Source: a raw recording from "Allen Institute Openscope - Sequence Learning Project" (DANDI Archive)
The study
Head-fixed mice on a running wheel passively watch three 2 s natural movie clips (A, B, C) while two-photon microscopy images four visual cortical areas at two depths each. Random-order sessions come before and after training with fixed A-B-C. The collection was made to ask whether cortical neurons come to predict a learned sequence, and whether this is common to several areas.

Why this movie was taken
One of many recordings, not chosen for its content. Random-order session, 43 min in, after 3 recorded training sessions; awake male mouse 680787, 103 days, Cux2-CreERT2;Camk2a-tTA;Ai93. GCaMP6f in upper-layer excitatory neurons brightens when a cell fires. Area LM, 258 µm deep. Left: fluorescence; right: dF/F against each pixel's clip median, 0% black to +24% white. Flickering speckle is noise. 142 frames, 0-59.26 s, about 0.42 s apart, 4 raw frames averaged each, smoothed; 1.21 µm/pixel. Onsets (s): grey -1.2, C 0.8, A 2.8, C 4.8, B 6.8, grey 8.8, A 10.8, C 12.8, A 14.8, B 16.8, grey 18.8, 20.8, B 22.8, grey 24.8, 26.8, B 28.8, A 30.8, grey 32.8, C 34.8, A 36.8, C 38.8, A 40.8, B 42.8, grey 44.8, C 46.8, 48.8, A 50.8, B 52.8, 54.8, 56.8, A 58.8. Running speed: 0 throughout.

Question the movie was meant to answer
Which cells, if any, change fluorescence, when, and does this relate to particular clips or grey screen?

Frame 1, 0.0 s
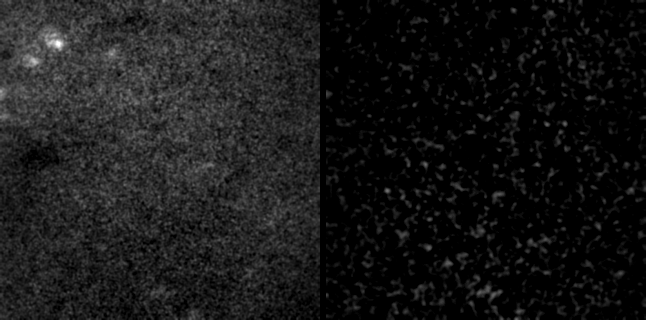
This is upper-layer cortex in LM, a higher visual area that in mice receives strong input from V1 and also feedback from elsewhere in cortex. Cux2-lineage excitatory neurons here carry GCaMP6f: spikes open voltage-gated calcium channels, calcium binds the sensor, and fluorescence rises within tens to hundreds of milliseconds, then decays over some tenths of a second, longer after a burst. In this same mouse line, wide-field two-photon sampling caught only about 16% of single spikes and 24% of spike pairs [PMC8060029], so a cell that looks silent may still be firing, while bursts should show. Between the somata lies neuropil, the mesh of labelled dendrites and axons, whose pooled calcium signal can follow shared input or arousal. The experiment asks whether these neurons respond to particular clips, and whether training on A-B-C leaves expectations that persist when order is random.

At this moment the mouse is stationary and viewing grey, 0.8 s before clip C. A small group of somata near one corner stands out in raw fluorescence, yet none shows a matching dF/F rise, so their brightness probably reflects high sensor content or resting calcium rather than firing now. The rest is dim, diffuse neuropil with few resolvable cells; a dark patch below the group is possibly a vessel or its shadow. The dF/F map holds only scattered speckle smaller than a soma, so the population appears quiet, at least above the detection limit.

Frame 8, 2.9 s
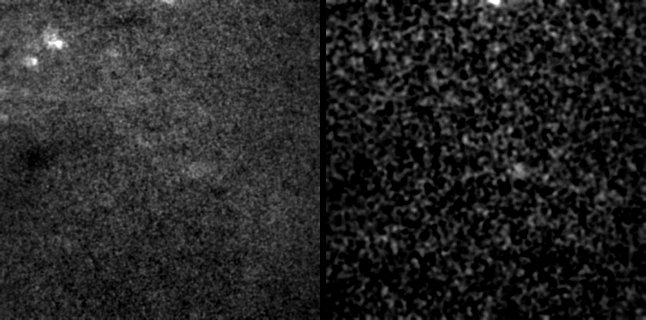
The tissue moves from quiet to weakly active during clip C. The pooled dF/F signal is sparse up to C's onset at 0.8 s, is already denser by 1.3 s, 0.5 s into the clip, and reaches nearly the whole field by 2.9 s. A rise this broad, starting this soon after the screen leaves grey, fits pooled calcium in the neuropil driven by visual input, though a slow change in arousal is possible. The mouse is not running, so locomotion is not the cause, and the bright somata keep their positions.

Against this background, a few cells stand out briefly. The brightest soma in the corner group peaks at 2.5 s, late in C, and no longer stands out at 2.9 s, possibly a short burst. At 2.9 s a spot at the upper field edge rises strongly and a mid-field, soma-sized patch rises weakly. Clip A began only 0.1 s earlier, so neither can yet be assigned to A rather than to late C.

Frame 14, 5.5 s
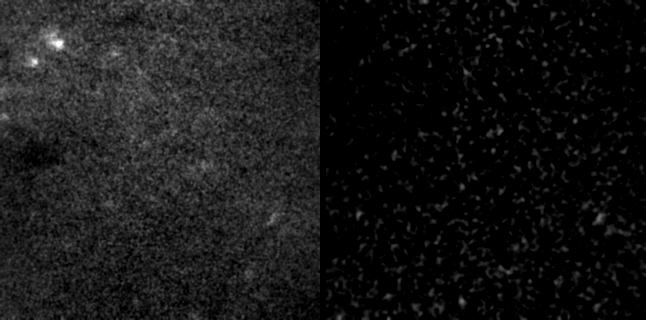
One neuron at the side edge of the field, above the dark patch, gives the clearest calcium transient so far. It rises by 3.8 s, 1.0 s into clip A, is brightest at 4.2 s, fades through 4.6 and 5.0 s and is gone by 5.5 s. This quick rise and roughly one-second fall suit a brief burst read out by GCaMP6f. A feature within A could have driven it, but one presentation cannot show selectivity. The bright somata hold their positions meanwhile, so sideways movement of the tissue is unlikely to have produced it.

The spot at the upper edge and the mid-field patch have gone by 3.4 s, too brief to count as responses to A. The brightest corner soma rises at 5.0 s, just after C begins, for one frame; a few spikes could do this, but the rise is small.

The field-wide signal is highest at 3.8 s, swings between frames, then falls to near-quiet by 5.5 s, early in C. The first C brought a rise at the same delay, so the neuropil is not simply switched on by C; clip content moment by moment, or arousal, may also set its level.

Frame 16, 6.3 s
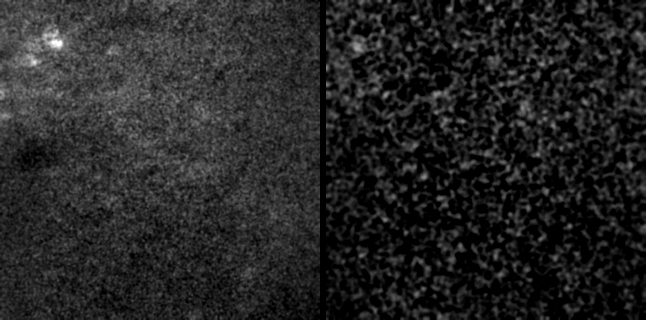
The neuropil switches from its quietest state to a broad, weak brightening in a single step. It is still dark at 5.9 s, 1.1 s into this second clip C, but dF/F is raised across the field by 6.3 s, most strongly on the side with the bright somata. The first C also brought a broad rise, but that one was under way by 0.5 s into the clip, so the timing agrees only loosely. Visual input shared by many fine processes, or arousal, could produce this, though nothing here measures arousal beyond the lack of running.

The strongest soma-sized rise lies beside the two brightest corner somata rather than on either, and those somata stay in place. A dimmer neuron in the group may therefore have fired briefly, but one frame cannot establish it. A cell on the opposite side, weakly raised at 5.5 s, fades as the field brightens. No neuron shows a convincing transient, and the edge cell that fired during A shows no clear repeat in dF/F.

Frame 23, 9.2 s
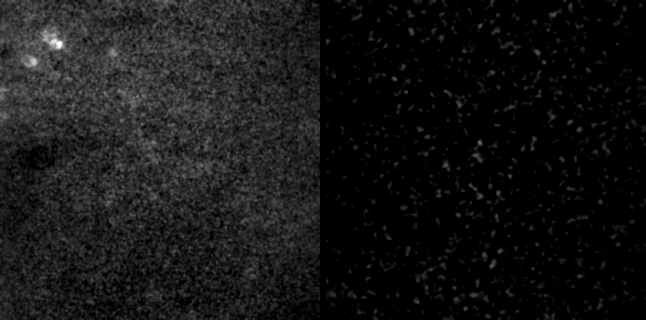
The clearest activity in this interval is in single neurons around the start of clip B, and it is brief. A soma just below the bright corner group, hardly visible before, brightens in both raw fluorescence and dF/F at 7.6 s, 0.8 s into B, is still as bright at 8.0 s and is gone by 8.4 s. Two consecutive frames followed by loss fit a short burst, although smaller patches beside it and on the corner group rise at 7.6 s too.

A second site at the side edge brightens at 6.7 s, just before B, for one frame. It lies about 30 µm from the edge cell that fired during the first A, so it is probably a different neuron and says nothing about that cell's preference. The upper-edge spot seen at 2.9 s returns strongly at 7.1 s, early in B; lying on the field border, it cannot be firmly identified as a cell.

The field-wide signal stays raised over much of B, dips at 8.4 s, rises at 8.8 s as grey begins, and collapses by 9.2 s, 0.4 s into grey. The collapse fits loss of visual drive, allowing for GCaMP6f decay. The dip within B needs another cause, perhaps clip content or spontaneous network activity, since the tissue shows no matching displacement.

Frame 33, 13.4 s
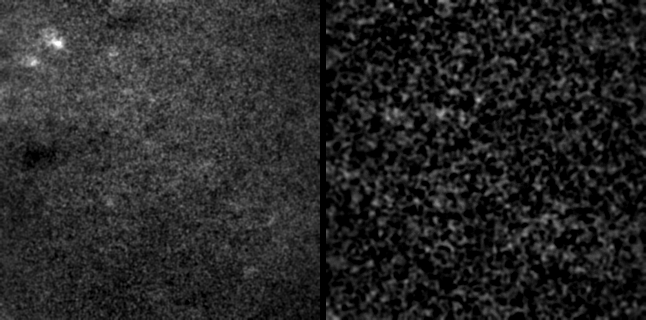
The pooled neuropil signal now follows the stimulus more closely. It stays near baseline in the grey frames from 9.2 to 10.5 s, rises a little as clip A begins at 10.8 s, weakens by 12.6 s, and reaches its highest level of the interval at 13.4 s, 0.6 s into clip C. Visual input shared by many fine dendrites and axons could produce this. In V1, neuropil responses to gratings are more reliable than those of nearby somata [PMC5519560], so a neuropil response without obvious somatic firing is not surprising. The weakness during A shows that the drive differs between clips or from moment to moment.

Individual neurons contribute little. The edge cell that fired during the first A shows no rise at 12.2 s, at the same 1.4 s delay at which it was still bright before, so its response did not repeat. The smaller bright corner soma rises weakly at 9.7 s, in grey, and again at 10.9 s, as A begins, each time for one frame; neither is strong enough to call a burst. A faint soma far from the bright group rises weakly at 12.2 s and is gone by 12.6 s, too brief to call firing.

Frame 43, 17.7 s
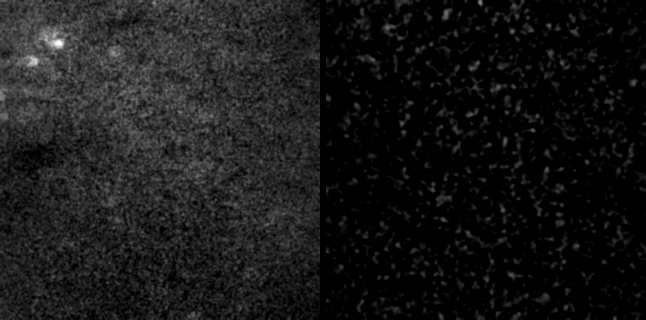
The population stays active through clip C, then quietens during clip A. The pooled neuropil signal is raised to 14.7 s, the end of C, and is low at 15.6 and 16.4 s, well into A. It rises again to 17.2 s, 0.4 s into B, and has fallen by 17.7 s. The two most recent As both came with weak signals, while C brought a stronger one, so clip content or adaptation to continuous stimulation could shape the level; arousal could too.

The smaller bright corner soma gives the clearest single-cell rise, in both raw fluorescence and dF/F, at 16.8 s. It is still raised at 17.2 s and has faded by 17.7 s, which fits a brief burst, but the timing cannot separate late A from B onset. At 17.2 s another soma, below mid-field, rises for one frame, 0.4 s into B. A soma-sized patch near the lower edge rises only at 16.4 s. The edge cell shows no clear dF/F rise 0.8 or 1.6 s into this third A, weakening the case that A drives it.

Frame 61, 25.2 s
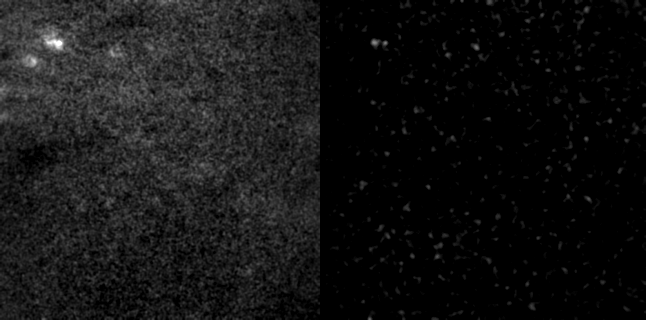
The neuropil gives its clearest stimulus-timed response so far. It stays close to baseline through 4 s of grey, with only slight rises near 20.2 and 21.4 s. It then jumps across the field by 23.1 s, 0.3 s into B, peaks at 23.5 s, declines through 24.4 s and is near-quiet by 25.2 s, 0.4 s into grey. A quick rise after a long blank, then decay while the clip continues, fits a visual onset response that adapts. The previous B, which followed other clips, brought only a brief rise, so what came before may matter as much as B itself.

Single cells contribute little. A soma far across the field rises at 20.6 and 21.0 s, in grey, so it fires without a clip. The brightest corner soma rises at 24.8 s, as B ends, and with the field quiet at 25.2 s it and the patch touching it show the clearest local signal, as two spots. Because this outlasts the neuropil response it is not part of the general brightening; a small burst is plausible, perhaps at B's offset, though one event cannot show that.

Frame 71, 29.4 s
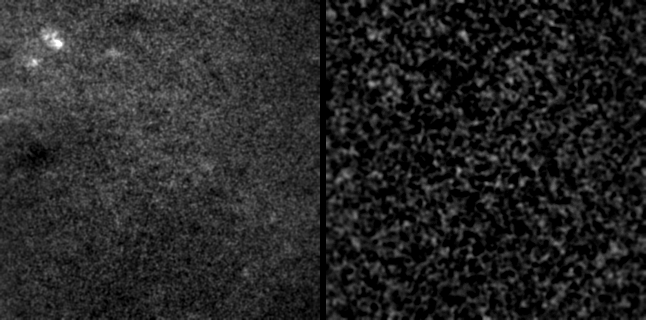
The pooled neuropil signal rises strongly without any clip, which is the clearest evidence so far that something other than the movies can drive it. LM stays near-quiet at 26.1 s, brightens slightly at 26.5 s, mostly away from the bright corner group, and is raised across the field at 27.3 and 28.2 s, all during continuous grey. It falls at 28.6 s, still in grey, and rises again by 29.0 s, 0.2 s into B, to a higher level at 29.4 s. That last rise resembles the one in the previous B, so visual drive is likely there, but the comparable rise in grey means the clip cannot take all the credit. Spontaneous network activity or arousal could do this in a still animal; the somata hold their positions throughout, so sideways tissue movement is unlikely to be the cause.

The rise on the brightest corner soma has gone by 26.1 s, as a small calcium transient would. A patch at the side edge, near the cell active during the first A, stands out weakly at 27.3 s only, too brief to call a transient.

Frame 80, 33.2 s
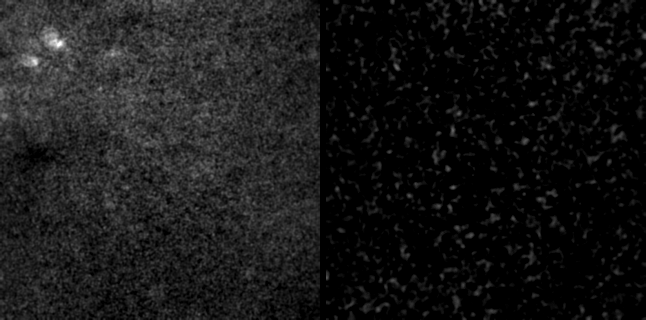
A neuron in the bright corner group, touching the brightest soma, gives by far the strongest signal so far. It is not distinct at 29.4 s, already saturates dF/F at 29.8 s, 1.0 s into B, and peaks at 30.3 s. It is down to about a third at 30.7 s and under a tenth at 31.1 s. This rise and stepwise fall over more than a second are what GCaMP6f should give after a strong burst, with many spikes flooding the cell with calcium. The signal at 29.8 s has a ring shape, as expected when calcium and sensor fill the cytoplasm around a dark nucleus, and the brightest soma beside it does not change, so movement into focus is unlikely. One event cannot show that the cell prefers B.

Other neurons follow. Patches below the group brighten at 30.3 s; a dim cell above the smaller bright soma rises at 31.1 s, and the faint soma beside the group at 31.5 s, 0.7 s into A, each for one frame.

The pooled neuropil signal dips at 30.7 s, is strong early in A, dips again at 32.4 s, and collapses at 33.2 s, 0.4 s into grey, as it did at 9.2 and 25.2 s. Loss of visual drive fits these three collapses, but the dips within clips and the earlier rise during grey argue against simple stimulus control.

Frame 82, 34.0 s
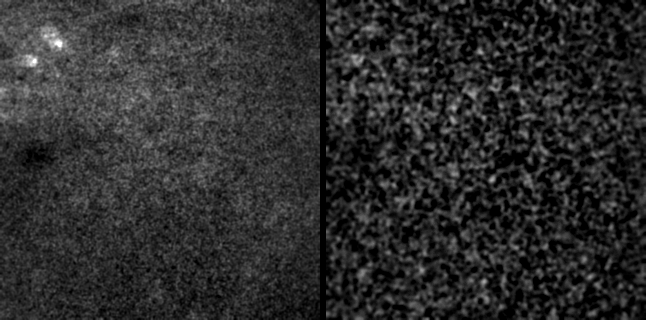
The pooled neuropil signal rises again without any clip, in a single step. LM is still quietening at 33.6 s, 0.8 s into grey, when dF/F is among the lowest so far, yet by 34.0 s it is raised across nearly the whole field, as strongly as in any clip. C is not due for another 0.8 s, so visual onset cannot be the cause. Like the rise at 27.3 s, this fits spontaneous network activity or arousal in a still animal. The bright somata stay in place between the two frames, which argues against sideways tissue movement, though a small change in focus cannot be fully excluded.

The smaller bright corner soma rises slightly above its surroundings at 34.0 s, and the edge region where a cell fired during the first A brightens weakly. Neither is distinct enough from the general rise, or seen for long enough, to call firing. The neuron that burst at 29.8-30.3 s shows no clear repeat.

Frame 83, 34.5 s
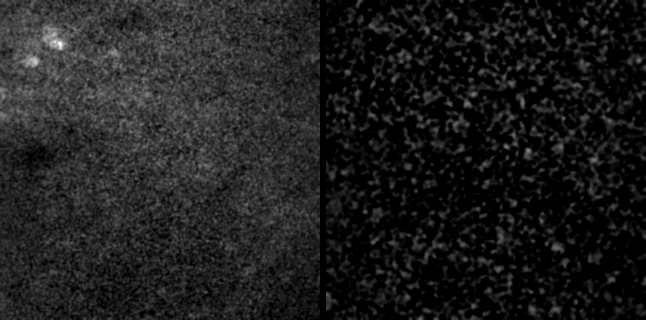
The rise in pooled neuropil signal at 34.0 s does not last: by 34.5 s LM has dropped back towards baseline, still in grey and about 0.3 s before clip C. Both the rise and the fall happened without a change of stimulus, so neither clip onset nor offset explains them. The raw field signal falls only to about half of its excess over the preceding baseline in this 0.4 s step, which GCaMP6f decay after a brief synchronous volley could readily give; a lone neuron lost two thirds of its signal in the same time at 30.3-30.7 s. The drop is strongest on the side with the bright somata, where the smaller bright soma also dims. The somata do not move, so a passing burst of network activity or arousal remains the better reading, though one such event in grey cannot identify its source.

No neuron shows a convincing transient. The slight rise on the smaller bright soma has gone, and a faint soma just visible beside the group in raw fluorescence has no distinct dF/F rise. Nothing here suggests that cells anticipate C.

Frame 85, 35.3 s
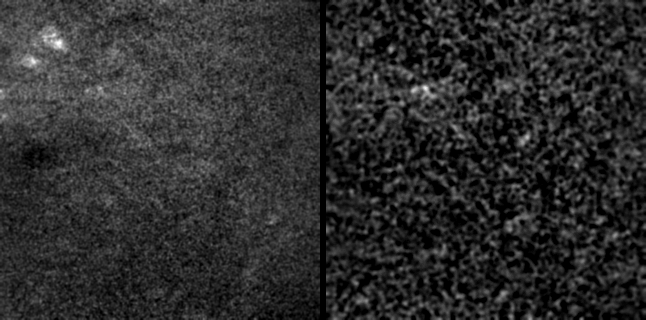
Shortly after clip C begins, the pooled neuropil signal rises again and one small site rises well above it. LM is still quietening at 34.9 s, 0.1 s into C and probably too early for a visible GCaMP6f response. By 35.3 s, 0.5 s into C, dF/F is raised across the field, most on the side with the bright somata. The delay resembles that at 13.4 s, 0.6 s into an earlier C, and at 23.1-23.5 s, early in B after grey, so shared visual input is likely. However, a similar jump occurred in grey at 34.0 s, so some of this could be spontaneous.

The clearest local rise is a soma-sized double spot below and beside the bright group, faint in raw fluorescence and absent at 34.9 s. It could be a neuron starting to fire to C, but one frame cannot establish that. Two mid-field patches rise more weakly, while the bright somata show no distinct dF/F transient.

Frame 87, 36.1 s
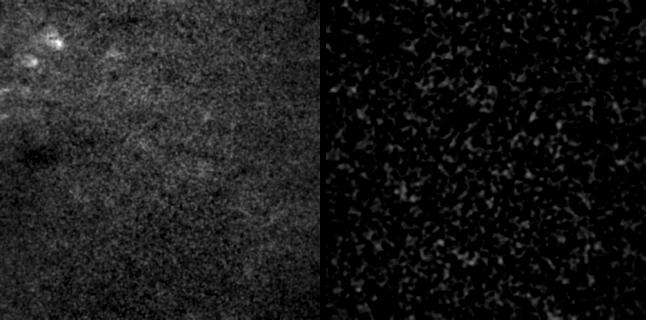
The pooled neuropil signal does not last through clip C. It is still raised at 35.7 s, 0.9 s into the clip, though already weaker away from the bright somata, and falls to near-quiet across the field by 36.1 s while C continues. Loss of the stimulus cannot explain this. A brief response to C's opening could, since natural clips vary from moment to moment and cortex adapts after an onset; the decline at 23.5-24.4 s within B had a similar form. The fall over two frames is not too fast for GCaMP6f.

The double spot below the bright group has largely faded by 35.7 s, so if a neuron fired early in C it did so only briefly. At 35.7 s, the edge region active during the first A and a mid-field streak, possibly a neurite, rise weakly, but both are gone by 36.1 s. The faint soma beside the bright group is again visible in raw fluorescence without a distinct dF/F rise, so no neuron shows a convincing transient.

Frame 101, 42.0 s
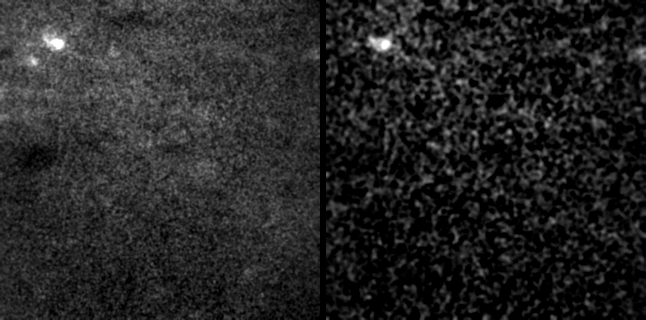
The brightest corner soma, with a dimmer part touching it, gives the strongest local rise of this interval at 42.0 s, 1.2 s into clip A. It is absent at 41.2 s and far exceeds the moderate field-wide rise, so a burst of spikes is the simplest explanation. The same soma rose for one frame at 38.7 s, at the end of the previous A, with a thin process leaving it, as expected if calcium entered the dendrite too. It lies about 15 to 20 µm from the neuron that burst at 29.8-30.3 s during B, and only that neighbour changed then, so these are two cells and the events here say nothing about the neighbour's preference.

Another soma, below the corner group, brightens in fluorescence and dF/F at 39.1 s, 0.3 s into C, is weaker at 39.5 s and is gone by 39.9 s. It occupies the place of the double spot seen early in the previous C, a hint of a repeated response. The upper-edge spot returns at 38.2 s, late in A, without consistent timing.

The neuropil signal is almost silent at 39.9 s, mid-C. Several earlier Cs also dipped around then, though not the first, so clip content could contribute alongside arousal.

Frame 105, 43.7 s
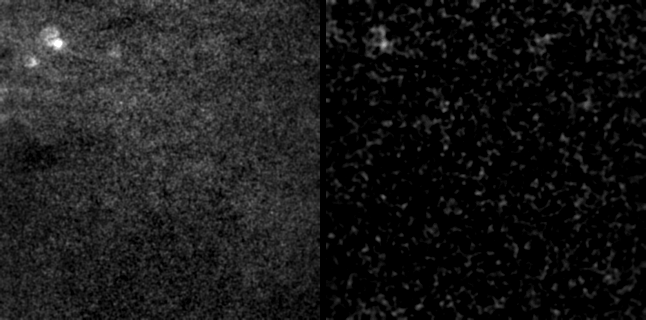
The brightest corner soma gives the longest-lasting local signal so far, still raised above its surroundings 1.3 s after it appeared. Its dF/F weakens at 42.4 s, is strong again at 42.9 s and 43.3 s, and is mostly faded by 43.7 s. Relative to the tissue around it, the soma itself dims only by about a fifth at 42.4 s, when the whole field also falls, so much of the apparent dip is shared with the neuropil. Continued firing, or two closely spaced bursts, explains this course. At 43.3 s the soma stays bright while the neuropil falls, which favours real firing. Because the rise began in A and was again strong only 0.1 s into B, B's onset is unlikely to be the trigger.

The touching neighbour that burst in an earlier B stays near its resting level here. The faint soma beside the group shows a weak dF/F rise at 42.9 s, gone by 43.7 s, too small to call firing. The neuropil is near-quiet 0.9 s into B, as at 17.7 s, giving no sign of a sustained B response.

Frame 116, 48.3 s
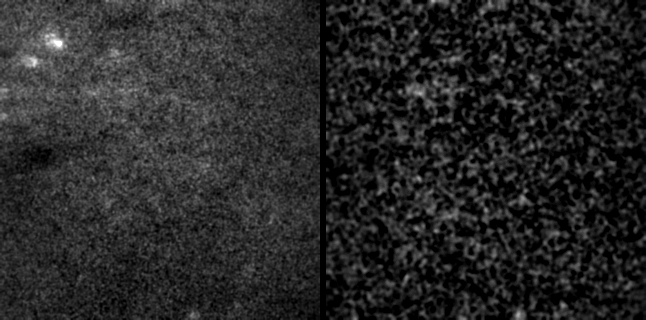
The pooled neuropil signal stays low through grey and rises during clip C, a clear match to the stimulus. It is near-quiet at 45.8 and 46.2 s, is raised across the field by 47.1 s, 0.3 s into C, dips at 47.9 s and is stronger at 48.3 s. Shared visual input fits this delay, as at 13.4, 23.1 and 35.3 s, though arousal could add to it. The strong signal 1.5 s into C weakens my 42.0 s idea that C's content causes a mid-clip dip. A diffuse extra rise at 48.3 s lies where a soma brightened early in the two previous Cs, so that cell may be starting to fire.

Two corner neurons are active one after the other as B ends. The brightest soma has largely faded by 44.6 s, then rises at 45.0 s, 0.2 s into grey, with a thin process visible beside it. The smaller bright soma brightens in raw fluorescence and dF/F at 45.4 s and is gone by 45.8 s. The neuropil stays quiet, so brief bursts are plausible, perhaps at B's offset or spontaneous. The smaller soma's earlier rise at 16.8 s fell around the A-to-B change, so no consistent trigger emerges. A lower-edge spot, seen at 44.6 and 48.3 s, may be a cell on the field border.

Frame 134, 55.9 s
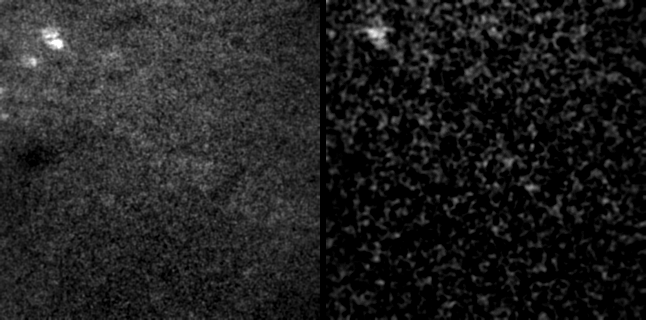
Single neurons now carry the clearest activity, while the pooled neuropil signal stays moderately raised through the unbroken run of clips. It declines from the repeat of C to 52.5 s, late in A, and recovers to 54.2 s in B, but does not return to the near-silence of most grey periods.

At 49.2 s, 0.4 s into the repeat of C, a soma below and beside the corner group shines strongly in raw fluorescence and dF/F, where a diffuse rise lay late in the first C. It fades through 49.6 and 50.0 s and is gone by 50.4 s, as GCaMP6f decay after a burst would allow. It lies where a soma rose early in C at 35.3 and 39.1 s, and has not clearly risen in A, B or grey, so a preference for C is now a reasonable suspicion. A mid-field soma fires at 51.3 s, 0.5 s into A, and fades by 51.7 s.

During the first B, a soma near the far lower corner rises at 53.4 s for one frame, and two edge cells brighten at 54.2 s. One is the cell that fired in the first A; still raised at 55.1 s, it is not exclusive to A. In the next B the brightest corner soma rises at 55.1 s, 0.3 s into the clip. Its touching neighbour joins at 55.5 s, when both saturate dF/F, and both fade by 55.9 s. The neighbour's two strong bursts, here and at 29.8-30.3 s, both fell in B, but several Bs brought none.

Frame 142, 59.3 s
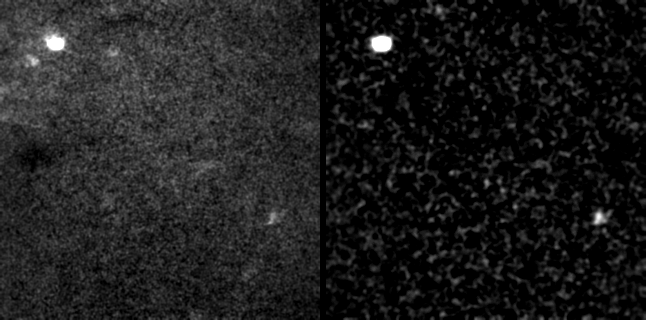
The brightest corner neuron now fires what is almost certainly a strong, prolonged burst, the most convincing activity of the movie. Its soma saturates dF/F by 57.2 s, 0.4 s into the third consecutive B, and branching dendrites light up with it, reaching farthest, more than 100 µm, at 57.6 s. Spikes propagating back into dendrites, perhaps with local dendritic spikes, would admit calcium there; in mouse layer 2/3, such spikes do open calcium channels in many, though not all, branches [PMC8979587]. Over 0.4 s frames, the spread reflects building calcium rather than conduction speed. The distal branches vanish by 58.0 s and the proximal ones almost entirely by 58.4 to 58.8 s, while the soma still saturates dF/F at 59.3 s; thin processes probably clear calcium faster. Connected branches and this ordered decay rule out focus shift as the main cause. The soma is already modestly raised at 56.7 s, at the very end of the second B, so firing may precede this B's onset. It also fired early in the second B, but not clearly in most Bs: selectivity remains unproven.

Other cells are active around the end of the second B. The faint soma beside the group flashes strongly at 56.3 s, is fading at 56.7 s and is gone by 57.2 s; a dim cell above the smaller bright soma rises at 56.3 s. A soma far across the field rises weakly then and strongly at 59.3 s, 0.5 s into A. Having also risen in grey at 20.6 s, it is not tied to one clip. From 56.7 s the neuropil is quiet, so activity is sparse rather than population-wide.

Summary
Spikes in these upper-layer LM neurons admit calcium, which GCaMP6f reports in somata, dendrites and the pooled neuropil. Individual neurons were sparsely active throughout. The neuropil fluctuated by a few percent, but its average was lower in grey than in clips, by about 1.5% of raw fluorescence, a gap that shuffling the stimulus labels almost never reproduced. It typically rose within 0.5 s of a clip following grey (23.1, 35.3, 47.1 s) and fell within 0.5 s of grey (9.2, 25.2, 33.2 s). It also rose in grey (27.3, 34.0 s). The bright somata never moved by more than about 1 µm, so sideways movement does not explain these swings.

Single neurons gave mostly brief rises: an edge cell in A (3.8-5.0 s) and B (54.2-55.1 s), a cell below the corner group in C (35.3, 39.1, 49.2-50.0 s), a mid-field cell in A (51.3 s) and a faint soma late in B (56.3 s). Two touching corner neurons were the strongest. One burst at 29.8-30.7 s and 55.5-55.9 s, both in B. The other, the brightest soma, was raised from 42.0 s in A to 43.7 s in B, again at 45.0 s in grey and 55.1 s in B. By 57.2 s it was in an almost certain strong burst: the dendrites brightened with the soma, then faded first, while the soma was still saturated at 59.3 s, after B gave way to A.

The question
The movie answers this partly. The neuropil is more active during clips than grey, with no clear difference between A, B and C. Another session from this mouse, running, shows the same clip-grey difference; two clips from area PM in other mice do not show it overall. For single cells the movie shows which change and when, but not whether any prefers a clip. The cell below the corner group is the best candidate: it rose in several Cs and not clearly in A, B or grey. The corner neighbour burst only in B, but in two of eight. The brightest corner neuron was active in A, B and grey, and its last burst may precede B's onset at 56.8 s. The edge cell fired in both A and B. One minute of random order cannot test learned prediction.

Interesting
First, the brightest corner neuron's dendrites brightened with its soma (57.2-57.6 s), over more than 100 µm, and cleared sooner. Back-propagating spikes, perhaps with dendritic spikes, could explain this, with faster clearance in thin processes. I am confident of the order, not the mechanism. Faster imaging of soma and branches, with patch recording, would test it.

Second, that neuron's strongest burst came around the third consecutive B, where adaptation might predict a weaker response, and while the neuropil was quiet. This could be facilitation by repetition, an internal state, or unusual excitability in this cell. I have low confidence, from one event. Comparing its responses to all repeated and isolated Bs over the session would test it.

Third, the neuropil was driven by clips yet also jumped during grey in a still mouse (27.3, 34.0 s). The grey events could reflect spontaneous network activity or arousal without running; a small focus change is less likely but not excluded. Pupil tracking and a calcium-independent reference fluorophore would separate them.

